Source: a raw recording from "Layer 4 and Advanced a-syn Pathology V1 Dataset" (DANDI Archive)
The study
Alpha-synuclein preformed fibrils, which seed Lewy-like aggregates, were injected into mouse primary visual cortex (V1), and neuronal calcium was later imaged there in vivo. One part covers layer 4 at 3-6 months; this recording belongs to the advanced-stage part (Thy1-jRGECO1a mice, 11-13 months).

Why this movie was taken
It is one of many runs collected to follow V1 activity; nobody chose it for what it shows. It is a spontaneous run from live mouse 1160, 11 months after injection; the file does not say whether this mouse got fibrils or was a control. Two-photon imaging of jRGECO1a, a red calcium indicator in excitatory neurons; it brightens when they fire and does not label aggregates. Left: fluorescence, fixed contrast. Right: same field, dF/F above each pixel's 30th percentile in the clip, 0% (black) to +33% (white); fine speckle is noise, embossed edges are motion. Clip 0-59.6 s, 150 frames, each averaging 4 raw frames (10 Hz; about 0.4 s per frame), an excerpt of a 3000-frame run. Frames were rigidly aligned and smoothed in time and space, so brief events are blurred. Spatial scale not recorded; the picture may be rotated or mirrored.

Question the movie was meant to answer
Which cells or regions, if any, change in fluorescence during spontaneous activity, when, how often, and together or separately?

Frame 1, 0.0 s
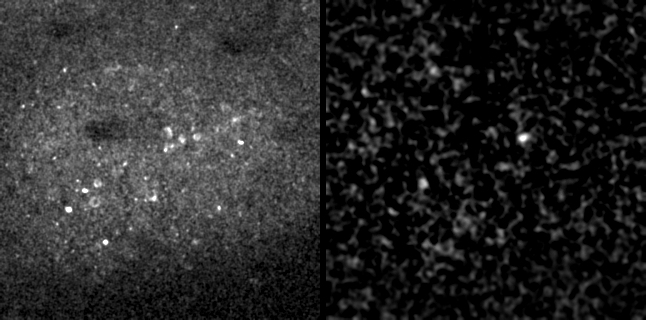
These are excitatory neurons in the visual cortex of a live, aged mouse, firing without a programmed stimulus. Spikes open voltage-gated calcium channels, and the calcium entering the cell body binds jRGECO1a and brightens it; pumps and buffers then clear the calcium, typically over about a second or less. Recurrent cortical connections, thalamic input and arousal can all drive such activity, so neurons may fire alone or together. In other work, seeded alpha-synuclein aggregates disturb synapses and excitability, but this mouse's treatment is unknown, so its activity cannot be attributed to pathology.

Several neurons appear as rings because the indicator fills the cytoplasm and largely spares the nucleus, while unresolved processes probably supply much of the diffuse glow. Dark oval gaps are probably blood vessels. Small, intense puncta that show no matching dF/F rise may be indicator accumulated in lysosomes or autofluorescent lipofuscin, common in old neurons, so brightness alone does not mean firing.

At the start, activity is sparse: one ring-shaped neuron in the central cluster has clearly raised calcium, and a ring-shaped cell in the other cluster may be weakly elevated. Their neighbours stay near baseline, arguing against a population-wide event at this moment. Whether the active neuron has just fired or is already recovering cannot be told yet.

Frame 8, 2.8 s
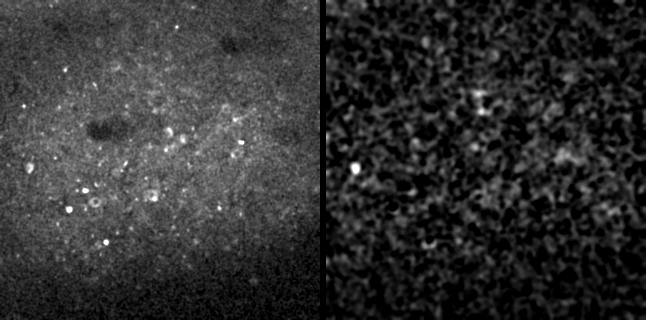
The first active neurons recover, then different cells and the surrounding neuropil become active. The central-cluster neuron loses more than half its signal by 0.8 s and is near baseline by 1.2 s, when its ring dims almost to the background, so it was already clearing calcium when the clip began. The weaker cell in the other cluster fades too, supporting a real transient there.

By 2.0 s a neuron near the edge of the field, beyond the largest vessel gap, gains calcium, and it stays bright through 2.8 s. That sustained rise suggests a burst or continued firing, not one isolated spike. From 2.4 s, two small spots beyond the central cluster and a broader patch on its other side also brighten, while a weak, patchy rise spreads through the tissue between cell bodies. The largest vessel gap does not brighten with it, so this probably reflects many dendrites and axons becoming active together, perhaps through shared input or arousal. Most identifiable somata still show no strong transient, so recruitment is partial.

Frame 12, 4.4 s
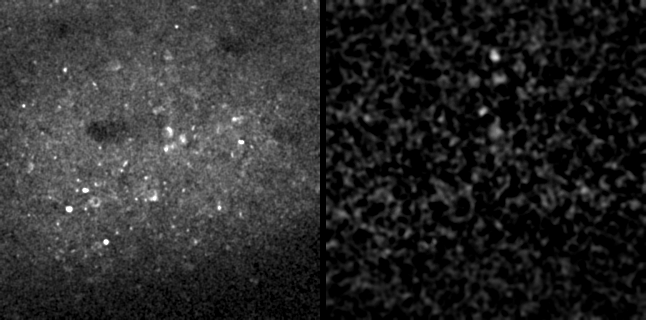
Activity passes from the first responders to a different small group, while the shared neuropil activity subsides. The edge neuron stays bright through 3.2 s, weakens by 3.6 s and is near baseline by 4.0 s. Its firing probably stopped or slowed, letting extrusion and buffering clear the calcium.

Of the two small spots beyond the central cluster, one fades early, while its neighbour stays bright through 4.0 s and declines at 4.4 s. This separation suggests different sources or firing histories; the persistent spot could be a small soma cross-section or a dendrite. From about 3.6 s, a cell in the central cluster rises weakly. Farther out, faint signals emerge at 4.0 s, and by 4.4 s one is clear and coincides with a newly visible soma-sized profile.

These staggered changes favour local firing over one whole-field shift in focus. The sites overlap in time, perhaps through shared input, but this single sequence does not establish a travelling wave.

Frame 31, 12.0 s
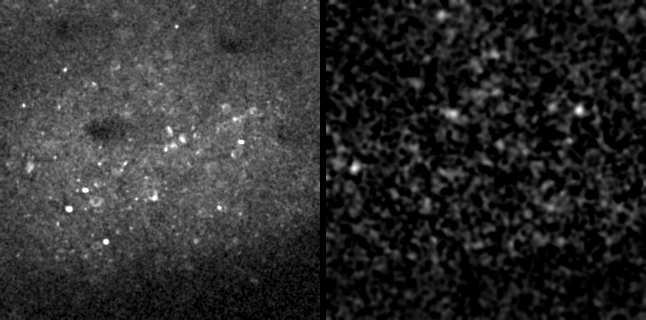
The network keeps firing sparsely, several sites become active again, and one brief shared rise recruits the neuropil at 8.8 s. The outer soma-sized profile that was active at 4.4 s peaks at 4.8 s and fades by 6.4 s, while the edge neuron has a weaker episode centred on 6.0 s. A source near a corner of the field fires twice, peaking at 6.8 and 8.8 s.

The ring-shaped central-cluster neuron seen at 0.0 s fires again at 8.4–8.8 s and is recovering by 9.2 s. Neuropil rises and falls over the same second, so a shared input is possible. A source between the largest vessel gap and the cluster is weakly active at 5.6 s and from 7.6 s, strongest at 9.2–9.6 s, and active again by 11.2 s. With no distinct soma there, it could be a dendrite.

On the far side of the cluster a cell rises by 10.8 s and stays strong through 12.0 s, when the edge neuron reactivates. The brightest puncta show no such transients, as expected for lysosomal indicator or lipofuscin.

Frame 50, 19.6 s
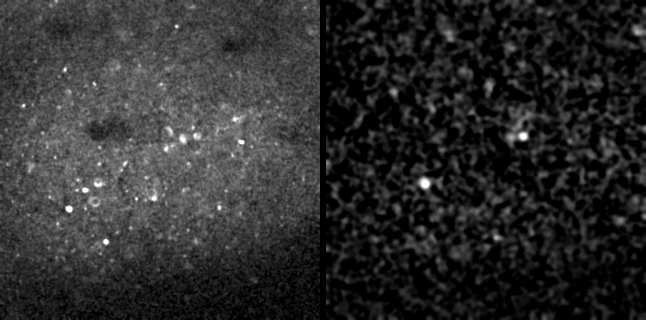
Two clustered neurons become the strongest responders, and several cells fire repeatedly while their neighbours stay quiet. The edge neuron weakens at 13.2 s, is strong at 14.4–15.6 s and returns to baseline by 16.4 s; it stays bright at 14.8 s, when the neuropil is at a low, so it can fire without a shared rise.

At 15.2 s the ring-shaped central-cluster neuron and a neuron in the cluster below the largest vessel gap, the same two raised at 0.0 s, start firing together. The central cell peaks at once and fades by 16.0 s, while the lower one peaks at 16.0–16.4 s and clears most of its calcium by 17.2 s. Both rise again from 18.0–18.4 s and are bright at 19.6 s, which suggests distinct bursts with recovery between them. Repeated joint onsets make shared or linked input plausible, although each cell's response lasts a different time.

Beyond the central cluster, a ring-shaped neuron is weakly elevated at 13.2 s, strong at 17.2 s and quiet by 18.4 s. The responding pair was barely visible at 12.0 s, so the resting picture misses functional neurons.

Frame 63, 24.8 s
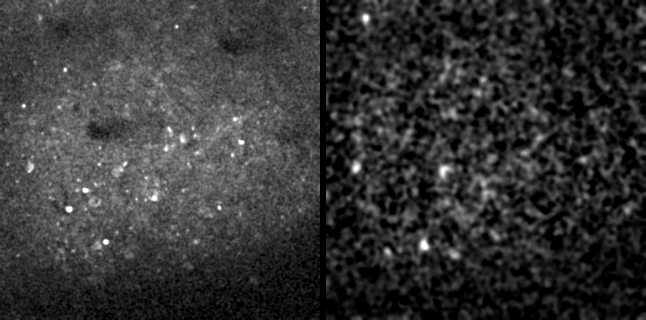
The network moves from separate repeated bursts into a broader co-activation at 24.8 s. The two clustered neurons stay bright through 20.4 s; the central one is near baseline by 21.6 s and the lower one by 22.0 s. The central neuron then fires again at 22.4–22.8 s, and the lower one shows a small rise at the same time before both fade. Their onsets still coincide, but the strength of each response differs, which suggests partly shared input.

A small source beside a fixed punctum is active from 20.0 to 21.6 s, at 23.2 s and at 24.8 s, dipping between, which suggests short recurrent bursts. Another cell, below the central cluster, is active mainly at 23.2–24.0 s.

After a quiet 24.0 s, about nine scattered sources, including the edge neuron, gain calcium by 24.8 s as the surrounding neuropil roughly triples its signal, from about 2% to 5% above baseline, the strongest shared rise so far. Shared input or an arousal change would explain this. The resting cells and vessel gaps hardly change, so refocusing is a poor explanation. The previously active pair does not join strongly, so recruitment remains selective.

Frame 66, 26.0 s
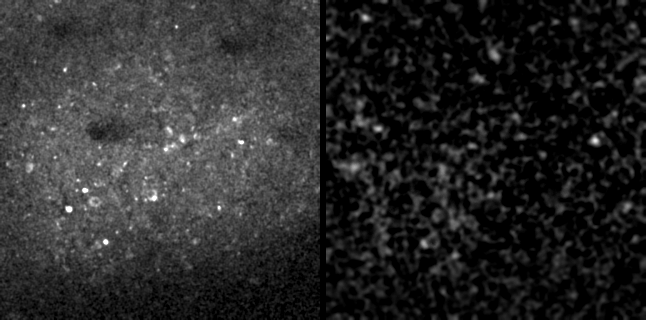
The co-activation ends over about a second, with the neuropil recovering first and the neurons trailing it. The edge neuron, the cell below the largest vessel gap, the one beside a fixed punctum farther below, and a small source near a corner all stay bright through 25.2 s, weaken at 25.6 s and are at about half their peak or less by 26.0 s. Neuropil stays raised through 25.2 s, then falls to its lowest level of this interval at 26.0 s. This nearly shared offset supports a brief common drive being withdrawn, perhaps an input burst or arousal fluctuation. In other Thy1-jRGECO1a mice the signal halves within about 0.2 s of the last visual response [PMC6181368], so the slower fall here probably includes a few late spikes as well as temporal smoothing.

Recovery is not uniform: a cell far beyond the central cluster peaks at 25.6 s and persists at 26.0 s, when its faint soma-sized profile appears, and a source near the upper vessel gap brightens at 25.6 s then weakens. Their rise as the background falls suggests local firing outside the shared event.

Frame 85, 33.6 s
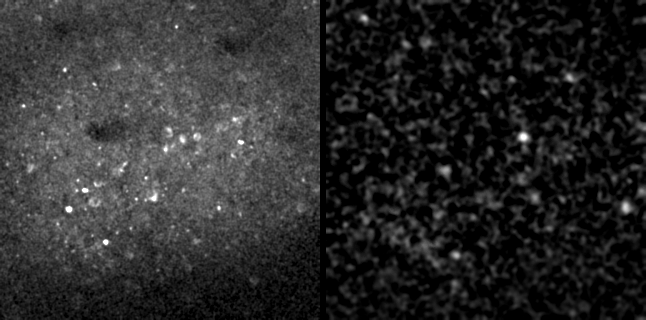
One central-cluster neuron enters a long period of activity while others join it only briefly. It is the ring-shaped cell that fired at 0.0, 8.8, 15.2 and 18–23 s. Its calcium is weakly raised around 26.8 s, climbs steeply from 28.4 s, peaks near +70% at 29.6 and 31.6 s with a partial dip between, and is still about +40% at 33.6 s. The indicator should clear within about a second, so five seconds of high signal implies sustained firing or closely repeated bursts, perhaps from persistent synaptic drive.

Its steep rise begins just after the neuropil's low at 28.0 s. By 28.8–29.6 s a second central-cluster neuron, the cell in the cluster below the largest vessel gap and a source below the central cluster join it. The first two recover by 31.2 s; the third peaks near 30.8 s and is quiet by 32.4 s.

Neuropil peaks modestly at 30.4 s, when a ring-shaped neuron beyond the cluster also fires, and stays slightly raised through 32.4 s. The edge neuron is active at 31.2–32.4 s and recovering by 33.6 s, when a faint cell near the opposite edge becomes active. A weak shared input is possible, but the differing durations suggest that each cell's own inputs or excitability shape its response.

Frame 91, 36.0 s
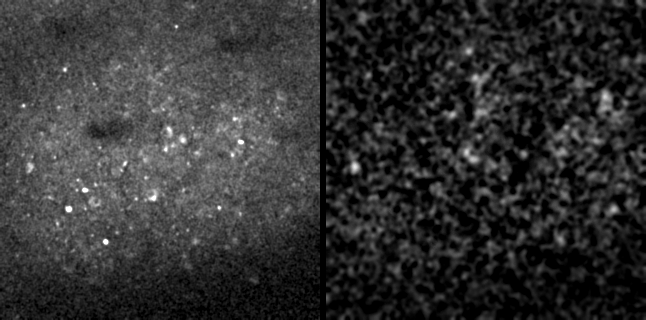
The central-cluster neuron ends its long active period, and after a short lull a weaker, shared activity builds in the neuropil. Its calcium is still high at 33.6 s, only slightly raised at 34.0 s and near baseline by 34.4 s, and its ring dims almost into the background. This fall within a second means the preceding signal was maintained by continued firing, not by slow clearance. The cell near the opposite edge recovers alongside it, while a source below the largest vessel gap stays weakly active through 34.8 s, so they do not all switch off together.

Patchy neuropil activity appears above that gap at 34.8–35.2 s and is widespread by 36.0 s, when the edge neuron fires again and a patch far beyond the central cluster brightens. Shared input or arousal probably recruits many processes but few somata. However, the upper vessel gap also becomes fainter, so a focus shift could contribute to the diffuse rise, and its uneven onset does not establish a wave.

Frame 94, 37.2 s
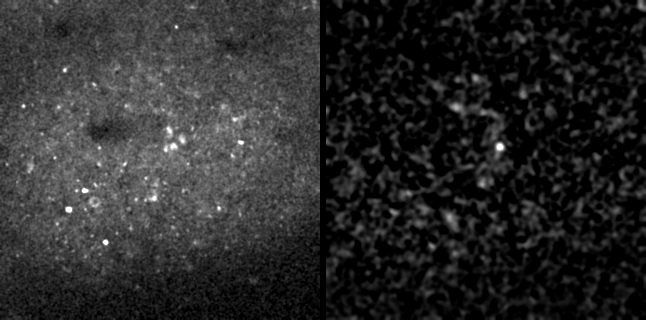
The shared activity ends within about a second, and the strongest signal moves to one compact source in the central cluster. The edge neuron peaks at 36.4 s, has lost nearly half its signal by 36.8 s and is only weakly raised at 37.2 s, while a source between the largest vessel gap and the central cluster fades slightly earlier. The far patch and much of the neuropil decline over the same period. As at 26.0 s, this nearly shared offset fits a brief common input being withdrawn, followed by calcium clearance.

The compact source is weakly raised at 36.8 s and very bright at 37.2 s, with only patchy, weak signal around it. It could be a small slice through a firing soma or a dendrite; a faint curved band approaching it might be a process, but no connection is resolved. However, the upper vessel gap sharpens as the neuropil falls, so a focus shift may contribute to that decline and could also have brought a lysosomal or lipofuscin punctum into the plane. Firing is therefore uncertain until its decay is seen.

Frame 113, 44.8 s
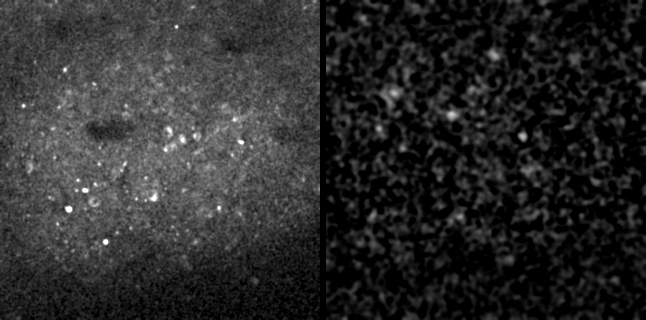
The network returns to sparse, staggered firing after one small group response, and the compact central-cluster source now behaves like an active neuron or dendrite. It is near baseline by 38.4 s, already rising at 39.6 s, very bright from 40.0 to 41.2 s and quiet by 42.4 s. Neighbouring puncta do not follow this cycle, so two bursts separated by calcium clearance explain it better than the focus shift raised at 37.2 s.

Neuropil on the far side of the cluster and above it rises at 38.0–39.2 s. At 38.8 s two cells well below the clusters fire strongly together, then recover by about 40 s, so a shared input is likely but recruits few somata. As that rise subsides at 39.6 s, a far-side source fires strongly.

The ring-shaped neuron that was active for so long before 34 s, silent since, fires briefly at 42.4 s and again at 44.8 s. Its turn after the compact source could come from different inputs and does not show inhibition between them. A softer source above the largest vessel gap peaks at 41.6 s and again near 44.4 s, staying raised between, probably through repeated firing. Two others brighten by 44.8 s as neuropil recovers from a low at 42.8 s.

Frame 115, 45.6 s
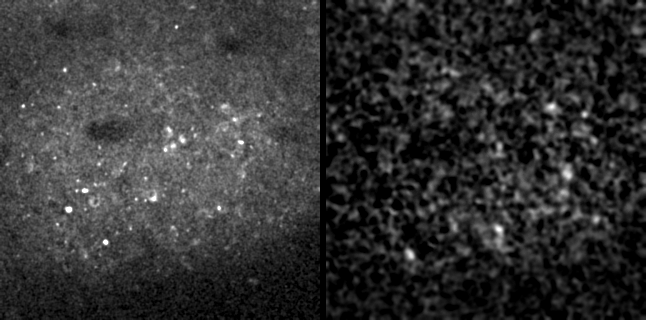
Activity passes to a new group of neurons, mostly on the far side of and below the central cluster, as a broader shared rise builds. The ring-shaped neuron that fired at 44.8 s is fading by 45.2 s and near baseline at 45.6 s, and the source between the largest vessel gap and the cluster fades more gradually, so their firing has probably slowed or stopped.

A ring-shaped cell beyond the cluster leads slightly, gaining calcium at 45.2 s and staying bright at 45.6 s, when its soma-sized profile becomes clear. By then another farther down that side and two well below the clusters are also bright, and neuropil is raised widely. Such staggered recruitment fits shared input or arousal acting on cells of differing excitability, but differences of one frame do not establish a wave.

A small focus shift may have revealed some of the later profiles or added to the diffuse rise. The first cell rose before the strongest diffuse change, which favours real firing there.

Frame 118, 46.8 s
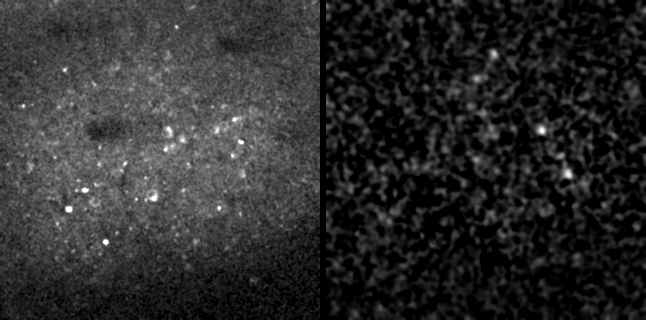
The shared activity peaks at 46.0 s and then breaks up in stages, leaving two neurons on the far side of the central cluster as the main responders. The cell that led the rise is fading at 46.0 s and near baseline by 46.4 s. The two well below the clusters stay bright through 46.0 s, lose about half their signal by 46.4 s and are near baseline by 46.8 s, probably as firing stops and calcium is cleared. The cell farther down the far side instead strengthens, is very bright at 46.0 and 46.4 s, and is weakening at 46.8 s, so it probably fired longer or harder.

A compact source between it and the central cluster joins abruptly at 46.4 s and stays bright at 46.8 s, when a matching small profile is visible. Its late onset favours local or delayed drive over simultaneous recruitment. Neuropil reaches about 5% above baseline at 46.0 s, stays raised at 46.4 s and then falls, as two weak sources appear nearer the upper vessel gaps. The vessel gaps brighten a little during the rise, so a focus shift may exaggerate it and contribute to the new source's appearance.

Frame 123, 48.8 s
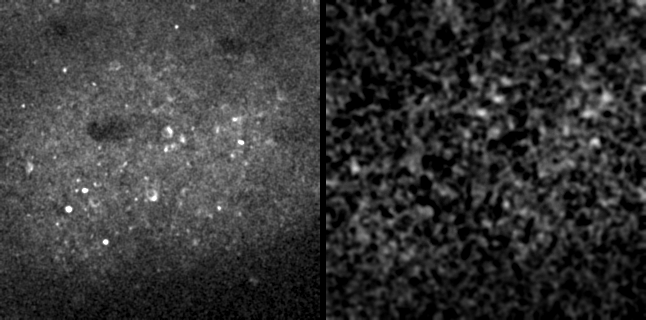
The network passes from the end of one shared event through a lull into another, with a few neurons firing in between. The neuron farther down the far side is near baseline by 47.2 s, when neuropil also reaches its low. The compact source beside it dips then, but strengthens again at 47.6 s, peaks at 48.0 s and has lost about half its signal by 48.8 s. This second rise, starting while the neuropil was low, supports a separate burst from a real cell or dendrite.

A ring-shaped neuron near an upper vessel gap peaks at 47.6 s and fades by 48.4 s. The edge neuron, probably the same one as before, follows, rising at 48.0 s, peaking at 48.4 s and already declining at 48.8 s. Neuropil builds from 48.0 s and is widespread by 48.8 s, when several sources on the far side of the central cluster join. Shared input or arousal fits, but the vessel gaps also brighten by several percent, so a focus shift may inflate the diffuse rise.

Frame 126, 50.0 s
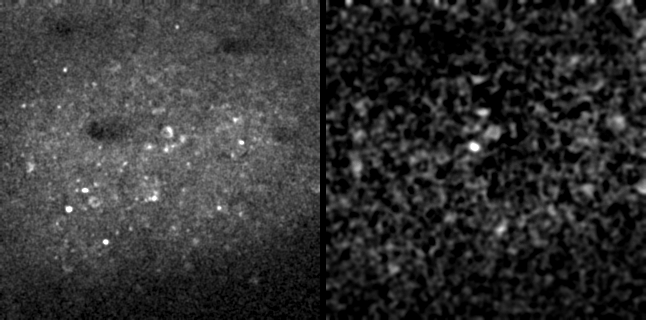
The second shared event subsides only partly before a new rise begins, while a compact source beside the central cluster becomes the strongest signal. Neuropil falls from about 5% to 4% above baseline by 49.6 s, then turns up again at 50.0 s. A source on the far side peaks at 49.2 s, stays bright at 49.6 s and is much weaker by 50.0 s, while another nearer the upper vessel gap weakens more gradually. This staggered recovery fits a weakening shared input, with some cells firing slightly longer before clearing their calcium.

The compact source rises steadily from 48.8 s and is brightest at 50.0 s. A ring-shaped central-cluster neuron is modestly raised throughout, and a small source above it persists, so local firing may accompany the shared drive. However, the central ring's outline is more complete than before, a ring-shaped cell in the lower cluster loses part of its outline by 49.6 s without a preceding transient, and the vessel gaps sharpen. The focal plane has therefore probably shifted, which could also have revealed the compact source; its decay is needed to judge firing.

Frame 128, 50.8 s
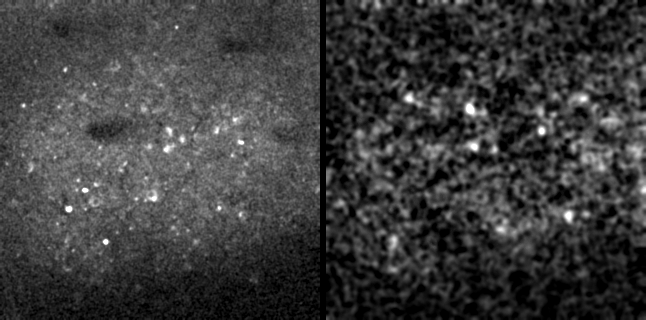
A broad burst of activity sweeps in many neurons at once, the strongest shared event so far. Neuropil climbs to about 7% above baseline at 50.8 s, on both sides of the central cluster and below it, and roughly fifteen compact or soma-sized sources rise well above it, against the usual handful.

A cell on the lower far side leads, rising abruptly by 50.4 s and staying bright. By 50.8 s a small source above the central cluster, a compact source beyond it, a soma-sized cell above that one, a source above the largest vessel gap and others toward the field's edges have joined. Renewed shared input or arousal probably reaches cells of differing excitability. The largest vessel gap hardly brightens, which favours real activity in the tissue over refocusing.

The compact source beside the central cluster peaks at 50.4 s and is weaker but still raised at 50.8 s, so it is starting to behave like a calcium transient. The ring-shaped central-cluster neuron loses much of its outline, and its remaining rise is barely more than its surroundings'. The edge neuron is only weakly active at 50.0–50.4 s. Small changes in resting outlines mean a focus shift may still contribute to the ring's fading and to individual new sources.

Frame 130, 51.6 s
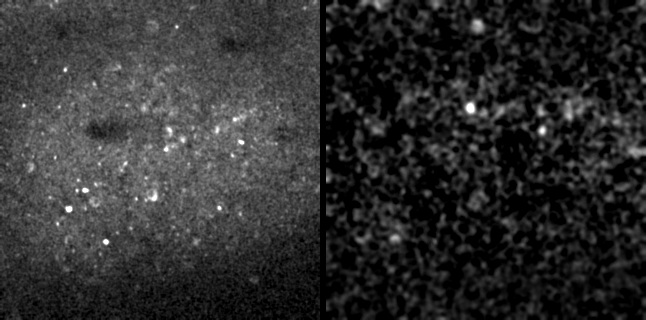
The broad event winds down over about a second, with cells and neuropil falling together and a few neurons outlasting them. The lower far-side cell and the compact source beside the central cluster have lost about half their signal by 51.2 s, and by 51.6 s the former is near baseline and the latter only weakly raised. The compact source's decline over more than a second supports a real calcium transient. The soma-sized cell that joined at 50.8 s and the source above the largest vessel gap also fade, as neuropil drops from about 7% to 6% and then 3–4% above baseline, probably because shared drive weakens.

The small source above the central cluster peaks at 51.2 s and stays very bright through 51.6 s, suggesting sustained firing. The compact source beyond the cluster also peaks at 51.2 s, then weakens, and a cell near the lower edge of the labelled tissue follows the same course. A ring-shaped neuron between the upper vessel gaps is clear at 51.2 s and persists at 51.6 s while neuropil falls, which favours local drive. However, a nearby gap changes by 51.6 s, so a focus shift may exaggerate the ring's appearance.

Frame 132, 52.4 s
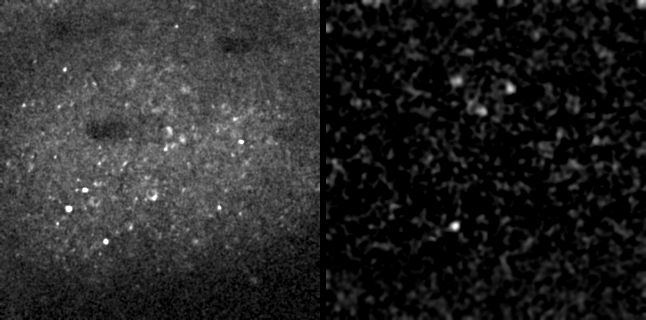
The shared drive has now largely ebbed, leaving four compact sources raised against an increasingly quiet neuropil. The ring-shaped neuron between the upper vessel gaps and the compact source beyond the central cluster are near baseline or close to it by 52.0 s, so their bursts were brief and their calcium cleared quickly. The small source above the cluster weakens sharply at 52.0 s and is nearly quiet by 52.4 s, ending its sustained activity.

A source immediately beside it, raised through the earlier shared events, remains weakly active at 52.0–52.4 s, probably a different soma or process with its own inputs. One beneath the lower cluster rises at 52.0 s and strengthens at 52.4 s, one farther above the central cluster is also raised, and a cell on the upper far side strengthens to 52.4 s, with a matching small profile. Rises while the neuropil falls favour local firing over renewed shared input. However, resting profiles also change, so a slight focus shift may contribute; the sources' decays will help decide.

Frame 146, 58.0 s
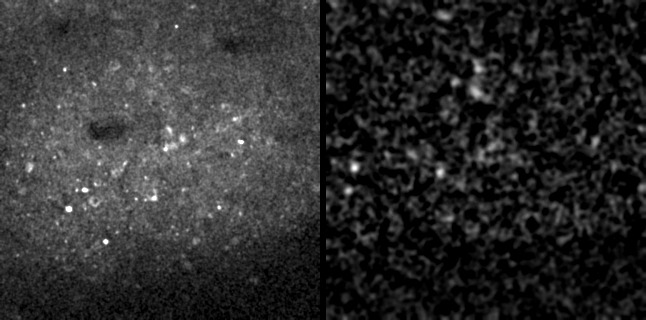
The network falls into a lull, restarts with two or three sustained neurons, then begins a modest broad rise. The four sources from 52.4 s are weak or near baseline by 53.2 s, which favours brief calcium transients, although a returning focal plane could look similar.

The neuron in the lower cluster that burst at 16–21 s is only weakly raised at 53.2 s, very bright at 54.4 and 55.2 s, weaker at 56.0 s and quiet by 57.2 s. This probably reflects sustained or repeated firing, because one spike's calcium should clear sooner. Its central-cluster partner, silent since 45 s, rises with it at 53.6–54.0 s and again at 56.0–56.4 s, but each time only briefly. The pair therefore keeps starting together while responding for different times, which fits partly shared input. A soma beside an upper vessel gap overlaps with them, fading by 57.2 s, while a ring-shaped far-side neuron is strong only at 55.2 s.

What is probably the edge neuron fires by 57.2 s and remains active at 58.0 s, as neuropil and scattered sources rise. Renewed shared drive fits, but this rise is far weaker than the one at 50.8 s.

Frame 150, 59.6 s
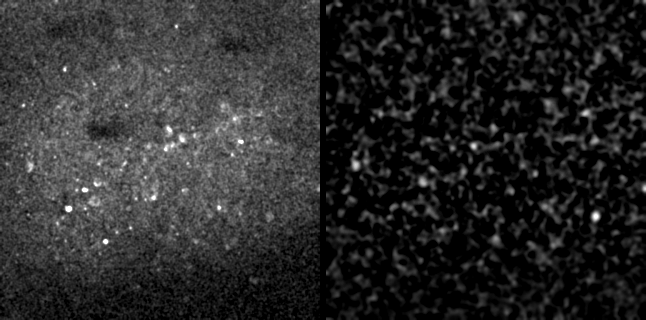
The modest broad rise fades in under a second, and firing narrows to a few neurons. The edge neuron, the source below the largest vessel gap and the upper patches lose calcium between 58.4 and 58.8 s as neuropil falls, again fitting withdrawal of a shared input.

A central-cluster neuron fires as the rise ends, bright at 58.4 and 58.8 s, weak at 59.2 s and near baseline by 59.6 s. The lower-cluster neuron that was active at 54–56 s follows: partly raised at 58.4 s, very bright at 58.8–59.2 s with a matching profile, then clearing. Its ring-shaped partner in the central cluster stays quiet this time, so the two are linked only loosely. Neighbouring puncta and the ring beside the lower cell do not follow, so local firing explains this better than refocusing.

A lower far-side cell rises gradually from 58.4 s and is strong by 59.6 s, as its soma-sized profile appears. The edge neuron may be reactivating, but the last frame is noisier.

Across the clip, selective, repeated bursts alternate with brief shared events, most of which involve few visible somata while the one at 50.8 s recruits many; neither feature identifies pathology here.

